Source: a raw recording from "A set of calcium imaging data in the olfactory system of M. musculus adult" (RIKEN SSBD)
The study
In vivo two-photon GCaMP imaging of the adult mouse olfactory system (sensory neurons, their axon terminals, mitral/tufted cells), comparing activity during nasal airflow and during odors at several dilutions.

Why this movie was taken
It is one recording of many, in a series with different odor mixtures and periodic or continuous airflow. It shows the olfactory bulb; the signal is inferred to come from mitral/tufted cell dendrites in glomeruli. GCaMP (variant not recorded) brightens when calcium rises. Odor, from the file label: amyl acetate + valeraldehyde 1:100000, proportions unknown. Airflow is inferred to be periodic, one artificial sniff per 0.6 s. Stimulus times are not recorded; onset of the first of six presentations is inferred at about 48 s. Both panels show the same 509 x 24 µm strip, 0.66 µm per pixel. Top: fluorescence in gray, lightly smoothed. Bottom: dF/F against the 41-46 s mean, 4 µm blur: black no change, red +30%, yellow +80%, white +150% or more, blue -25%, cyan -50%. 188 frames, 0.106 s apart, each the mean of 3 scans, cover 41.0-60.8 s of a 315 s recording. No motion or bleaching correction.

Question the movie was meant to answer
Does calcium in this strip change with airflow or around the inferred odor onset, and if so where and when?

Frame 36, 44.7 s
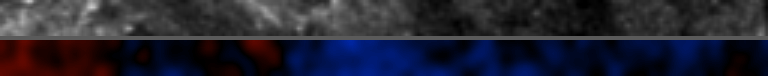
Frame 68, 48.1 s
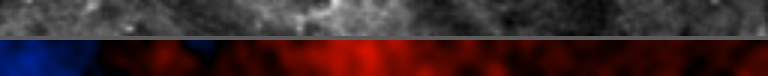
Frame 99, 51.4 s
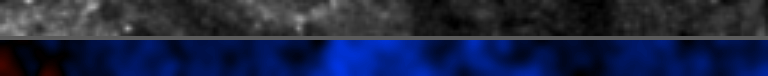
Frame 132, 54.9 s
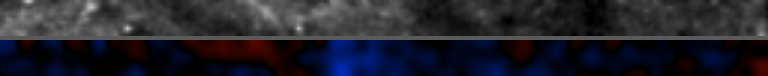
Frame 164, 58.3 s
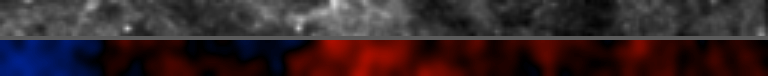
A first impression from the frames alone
Odor recruits the airflow-opposed neuropil almost in step, then the opposition returns before the response has ended. Seen in frames: before odor the first 60 µm is below its mean when the rest of the strip is above it, and the reverse. At 49.5 and 50.0 s it rises with the rest; the notes measured a lag of about 0.15 s, shorter than the half cycle of about 0.3 s. By 50.5 s it is below its mean again while the 205-270 µm neuropil is still about 30% up. The edge near 60 µm is the same for the airflow swing and for the odor response. Inference: one glomerular border may carry both, with weak airflow suppressing or phase-shifting this glomerulus while receptor-driven glutamate overrides that. Alternatively, the negative swing is movement in depth that a real odor signal simply swamps. The shared edge favours separate glomeruli but does not prove it, because a structural border would also mark a movement difference.

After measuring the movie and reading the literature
Opposed airflow patch joins odor response, slightly late
In a strip of mouse olfactory bulb, a patch that dims when its neighbors brighten with each puff of air brightens along with them, about a tenth of a second late, when a smell arrives, and afterwards its opposed rhythm is unchanged; whether the rhythm pauses or continues underneath during the smell could not be settled.

Limits come first. An inert marker, GABA block and the other five odor presentations are not available, and my test of what the rhythm does during odor is undecided.

What is seen: each artificial sniff brightens most of this bulb strip, while the first 60 µm dims. The two areas correlate at -0.77 before odor and at -0.74 in the second periodic movie (2 of 2); the opposition is absent in the one continuous-airflow movie. In the main movie every pixel of the patch is antiphase, none beyond 105 px. Registration shows at most 0.05 px of movement at the airflow rate. Bright dots were poor movement controls: the usable one is slightly modulated in one movie and at noise in the other, so axial movement is not excluded. Averaging and smoothing could blur the lag but not invert one patch.

With odor the patch brightens with the rest, lagging the 205-270 µm neuropil by 0.15 then 0.09 s, and by 50.4-50.5 s it is slightly below baseline while that neuropil is still +68 to +44%. The first reader saw this correctly. Lag has the same sign on 6 of 6 peaks in three movies, including continuous airflow, where no opposed rhythm exists to be overridden. So the lag belongs to the odor response. It is not unique to the patch: the 65-200 µm region also lags. The early dip falls at the trough predicted from the patch's pre- and post-odor rhythm, whose phase did not change. It occurs in 2 of 2 periodic movies and not in continuous airflow.

Does the opposed rhythm continue under the odor response, or is it suppressed? A fit with the continuous-airflow odor response plus the extrapolated rhythm gives a full-size rhythm (0.97 and 0.96), and simulations separate the alternatives. But that window includes odor-free edges. Within odor alone the gain is 0.6-1.2, in the nine central frames 0.2-1.05, and wrong-region templates also give gains up to 0.8; in three brighter regions addition fails. I therefore put addition at about 55% and at least partial suppression at about 35%.

The shared border near 60 µm favours separate glomeruli (inference). Lateral inhibition, late excitation and inverted receptor input are all untested; glutamate imaging shows that latency diversity and suppression can already lie in the input (PMC8059884). The nearest opened paper on opposed sniff phases is PMC6030445. The likely source, Iwata et al. 2017, could not be opened; from memory it treats airflow oscillations and odor phase shifts. This is one patch, probably one animal: a new case of a known kind.

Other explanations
1. Odor suppresses or overrides the opposed rhythm, which returns when odor drive ends (first reader). For: A and B correlate up to +0.89 and +0.73 during odor; the strictest fits allow gain near 0.2; in regions B, D and E the rhythm does not add (gain -0.20 to 0.34), though saturation or template error may cause that. Against: A's 49.0-50.25 s fits stay positive. About 35%, mostly partial suppression.
2. Axial movement produces the negative swing. For: no inert marker; planes apparently differ between movies; the bright dot at 84 µm is modulated at 0.060 of contrast in movie 30 (null 95% 0.048). An earlier peak-based measure of it gave only 0.006, so the dot is ambiguous. Against: uniform sign with sharp border, no in-plane shift, same dot at noise in movie 32 (0.033, null median 0.035), swing absent in continuous airflow. About 15%; airflow-locked movement would also vanish in continuous flow.
3. Scattered light from B makes A's odor response. Against: the 65-100 µm gap responds less than A in movie 30, and A lags. About 5% in movie 30, more possible in weak movie 32.
4. Frame averaging creates the lag. Lag is about one frame, but A and B share frames and 6 of 6 peaks agree in sign. Below 5%; its size is uncertain.

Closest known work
Nearest opened: PMC6030445 - awake mitral and tufted cells lock to opposite parts of the sniff (inhalation vs exhalation). Same kind of opposition; differs: cell types by electrophysiology, not neighboring glomerular territories.
PMC8059884 (opened): glutamate onto M/T dendrites has glomerulus-specific onset latency (-70 to 87 ms, 10th-90th percentile), and calcium suppression is nearly always accompanied by glutamate suppression. Covers the lag, and argues that lateral inhibition need not be invoked.
PMC5179112 (opened): respiration gates optogenetic sensory responses by phase, a counterexample to simple addition; differs: spikes, light.
PMC7378796 (opened): sniff-locked GCaMP in OSN and M/T; no opposed border under odor in passages read.
PMC13116878 (opened): states that in Iwata 2017 airflow-responsive mitral dendrites projected to 80% of glomeruli and OSN axons responded in about 50%.
PMC3027679 and PMC3610170 (opened): flow-rate effects and sniff-based prediction; no test of opposed phase plus odor in passages read.
Iwata et al. 2017: not opened, probably the source.
Left as new: only this one patch's within-movie comparison of odor lag, opposed rhythm and return, with the continuous-airflow counterpart.

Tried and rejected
Strong additive claim: rejected as firm after narrow-window and wrong-template fits. Bright puncta as inert markers: 84 µm dot ambiguous, 199 µm dot saturates and follows odor. Registration: no sizeable motion. Colour panel for B amplitude: clipped, so gray was used. Lasting phase reset: none. Special lag of A: not unique, the 65-200 µm region also lags by about 0.05-0.09 s. Rhythm template advanced 0.06 s fits slightly better, so a small phase advance is possible; half-cycle templates fit equally well with negative gain, as they must; with the time shift left free, quarter-cycle controls gave unstable gains. Different A odor size in movies 30 and 32: plane, order and mixture confounded.
Processing of raw data: 3-scan averaging, offset, gamma and smoothing can change amplitudes and blur a lag of about one frame, but cannot invert one patch only at the airflow rate. The excerpt of one presentation prevents averaging.

